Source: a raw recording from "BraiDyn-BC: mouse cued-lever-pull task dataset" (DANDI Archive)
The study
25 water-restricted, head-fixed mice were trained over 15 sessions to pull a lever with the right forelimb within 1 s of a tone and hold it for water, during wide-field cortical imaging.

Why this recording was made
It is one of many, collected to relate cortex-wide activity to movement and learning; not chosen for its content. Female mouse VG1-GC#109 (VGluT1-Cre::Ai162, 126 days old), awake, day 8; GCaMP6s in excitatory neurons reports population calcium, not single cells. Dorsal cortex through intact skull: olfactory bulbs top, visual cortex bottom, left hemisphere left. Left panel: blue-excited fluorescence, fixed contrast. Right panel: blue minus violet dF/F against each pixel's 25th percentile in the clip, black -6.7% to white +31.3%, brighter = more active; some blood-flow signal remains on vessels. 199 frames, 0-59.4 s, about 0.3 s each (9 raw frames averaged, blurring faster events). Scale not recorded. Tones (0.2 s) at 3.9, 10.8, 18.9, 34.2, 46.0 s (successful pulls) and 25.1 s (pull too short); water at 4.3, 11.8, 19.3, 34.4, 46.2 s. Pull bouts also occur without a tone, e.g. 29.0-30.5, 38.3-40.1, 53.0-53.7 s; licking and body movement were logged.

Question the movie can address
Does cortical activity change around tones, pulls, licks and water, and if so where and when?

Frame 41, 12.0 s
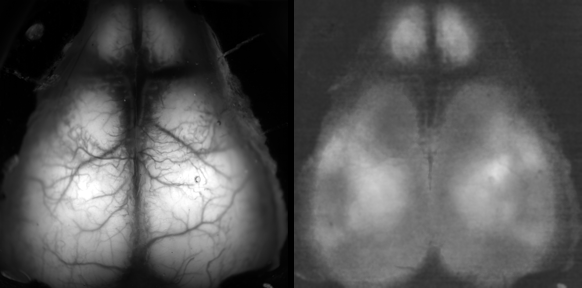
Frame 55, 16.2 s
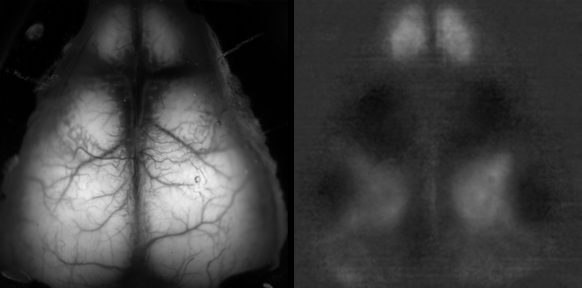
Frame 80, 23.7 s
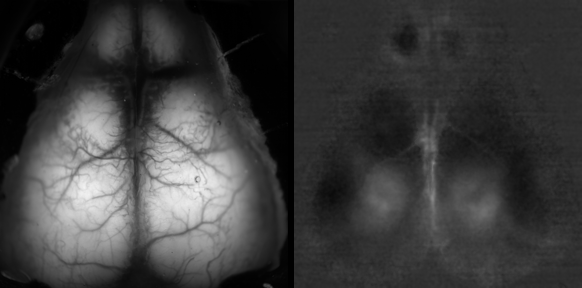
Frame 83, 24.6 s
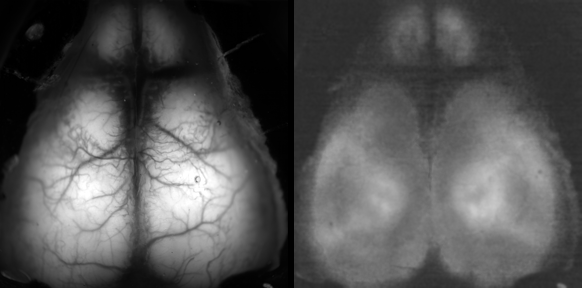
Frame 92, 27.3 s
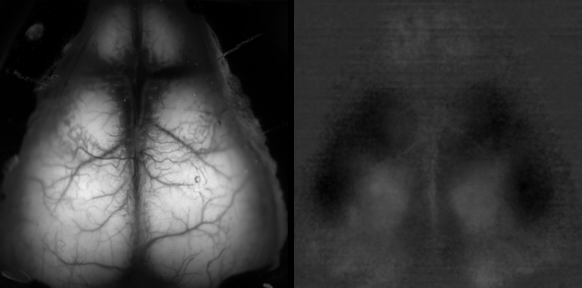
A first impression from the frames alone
A frontal-barrel network opposes limb-trunk cortex in the low-movement state. Frames: at 18.6 s, before the tone, medial frontal and lateral patches are active on both sides while limb-trunk cortex is dim. Weaker versions occur at 9.9 and 55.8 s. The polarity reverses at 16.2, 27.3 and 31.5 s, when limb-trunk cortex stays active and the frontal-barrel band is below baseline. Known: whisker motor and barrel cortex are strongly connected, and whisking recruits both. Inference: the mouse may switch between a whisking or sensing state and a limb-feedback state, and the opposition may reflect cross-network suppression rather than lack of input.

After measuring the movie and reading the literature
Frontal cortex peaks first, limb cortex lasts longer
In a still mouse, a frontal motor patch and the probable whisker area light up together on both sides, but limb cortex usually rose weakly with them rather than falling (30 of 35 rises in six clips from four mice), so the apparent see-saw looks like a timing difference with a blood-flow contribution.

Three tests that could decide the mechanism were not available: whisker video, raw violet with the authors' correction, and GFP controls. What follows concerns six one-minute clips from four mice.

The first reader's picture is real. At 18.3-18.6 s, in a nearly still mouse, a medial frontal patch and a lateral, probably barrel, patch are bright on both sides while limb-trunk cortex is near baseline. The map is reversed at 16.2, 27.3 and 31.5 s. It is bilateral, unsaturated and above background, and the index follows low load (r -0.81).

The proposed opposition is not supported. If frontal-barrel activity suppressed limb cortex, limb signal should fall as it rises. With no lever or lick contact and low load, limb cortex rose in 30 of 35 such events, and in 30 of 35 in blue light alone; it fell in five. Raw correlations are positive and survive behavioural regression; negative ones appear only after global regression. Opposed frames are rarer than with shifted limb traces (13 against 28.6). Scatter or shared arousal could add to the positive coupling, so weak hidden inhibition remains possible.

Timing explains the picture better. Frontal signal peaked before limb signal in 41 of 51 pull bouts, and limb exceeded frontal-barrel signal 0.9 s after the pull in 46 of 50. The reversed frames lie 0.5-1.1 s after bouts. This is not a clean delay: change correlations mostly peak at zero lag, one mouse showed the order in only 3 of 6 bouts, two mice had frontal peaks after pull onset, and a frontal dip below baseline was seen only in the main movie. The source paper reports the same difference: secondary motor cortex returns quickly, upper-limb and nose cortex stay raised (Fig. 7 text).

The display contributes. Between polarities frontal and barrel cortex change 8-9% in blue, but limb cortex changes 0.9% in blue and 7.3% in reconstructed violet. Violet in limb cortex trails blue by 0.9-1.2 s in six of six movies, as blood flow would. Over-correction is not proved: vessel-scale slopes are near 1, and the day 4 movie keeps -4.4% in blue. Choosing single frames from a one-minute clip, 0.3 s averaging and the per-pixel baseline can also exaggerate a see-saw; they do not create the paired patches.

The co-active patches match the bilateral barrel-motor network in PMC5328594. The picture appears in four of five other movies, never above its shifted-trace level, and is absent in one. Whisking is plausible but unseen.

Verdict: a familiar motif plus a timing difference and a blood-flow contribution; no evidence for cross-network suppression.

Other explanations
(1) Cross-network suppression of limb cortex: predicts T falls as F/B rises; it rose in 30 of 35 still rises. Weak inhibition masked by scatter or arousal is not excluded. About 5%.
(2) T's displayed swing made wholly by violet subtraction: for, T changes little in blue in the main movie (+0.9%) and day 1 (+2.0%); against, day 4 keeps -4.4% in blue and vessel-scale slopes are near 1 (biased by shared motion). About 15% as the whole account, large as a contributor. F and B changes are present in blue.
(3) Global-regression artefact: accounts for strong anticorrelation values and maps, not for raw frames.
(4) Whisking versus limb-feedback states, without opposition: plausible, about 40%, compatible with the best explanation; whisking untested.
(5) Motion, noise, saturation: unlikely.

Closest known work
Nearest: PMC12307678 (opened), same dataset: MOs recovers quickly, somatosensory limb areas stay raised. Same: the timing difference. Differs: a representative session, no barrel patch or still-state opposition in passages read.
PMC5328594 (opened): barrel-neuron spike-triggered maps show bilateral barrel and motor cortex, called a consensus network. Same: the co-active motif. Differs: no task, no limb comparison seen.
PMC10592480 (opened): cortex-wide patterns of rest and locomotion, whisking tracked; similar state idea, different task.
PMC9671502 (opened): self-initiated lever pulls, motor and limb cortex change beforehand; no barrel-frontal versus limb claim seen.
PMC12119086 (opened): blood-flow occlusion in GFP mice can approach indicator-sized signals; supports caution.
PMC10860602, PMC13326863 (abstracts only): whisking-related inputs to barrel cortex; whisking events with body twitches.
Left as new: nothing beyond a small per-movie count that limb cortex does not usually fall.

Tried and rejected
Negative correlations after global regression: forced by the method. Per-ROI regression of blue on violet: many coefficients negative, not a valid correction. Image motion as body-movement proxy: r 0.23 with load, too weak. Vessel-scale coefficient: shared motion may bias it. Coupling on 20 quiet frames and on lever-quiet time that still held licking and movement were replaced by a strict stillness test, which cut 96 rises to 35 and left the direction unchanged. First draft's statement that frontal and barrel signals generally precede pull onset and fall below baseline afterwards: withdrawn, true of the main movie but not of all.

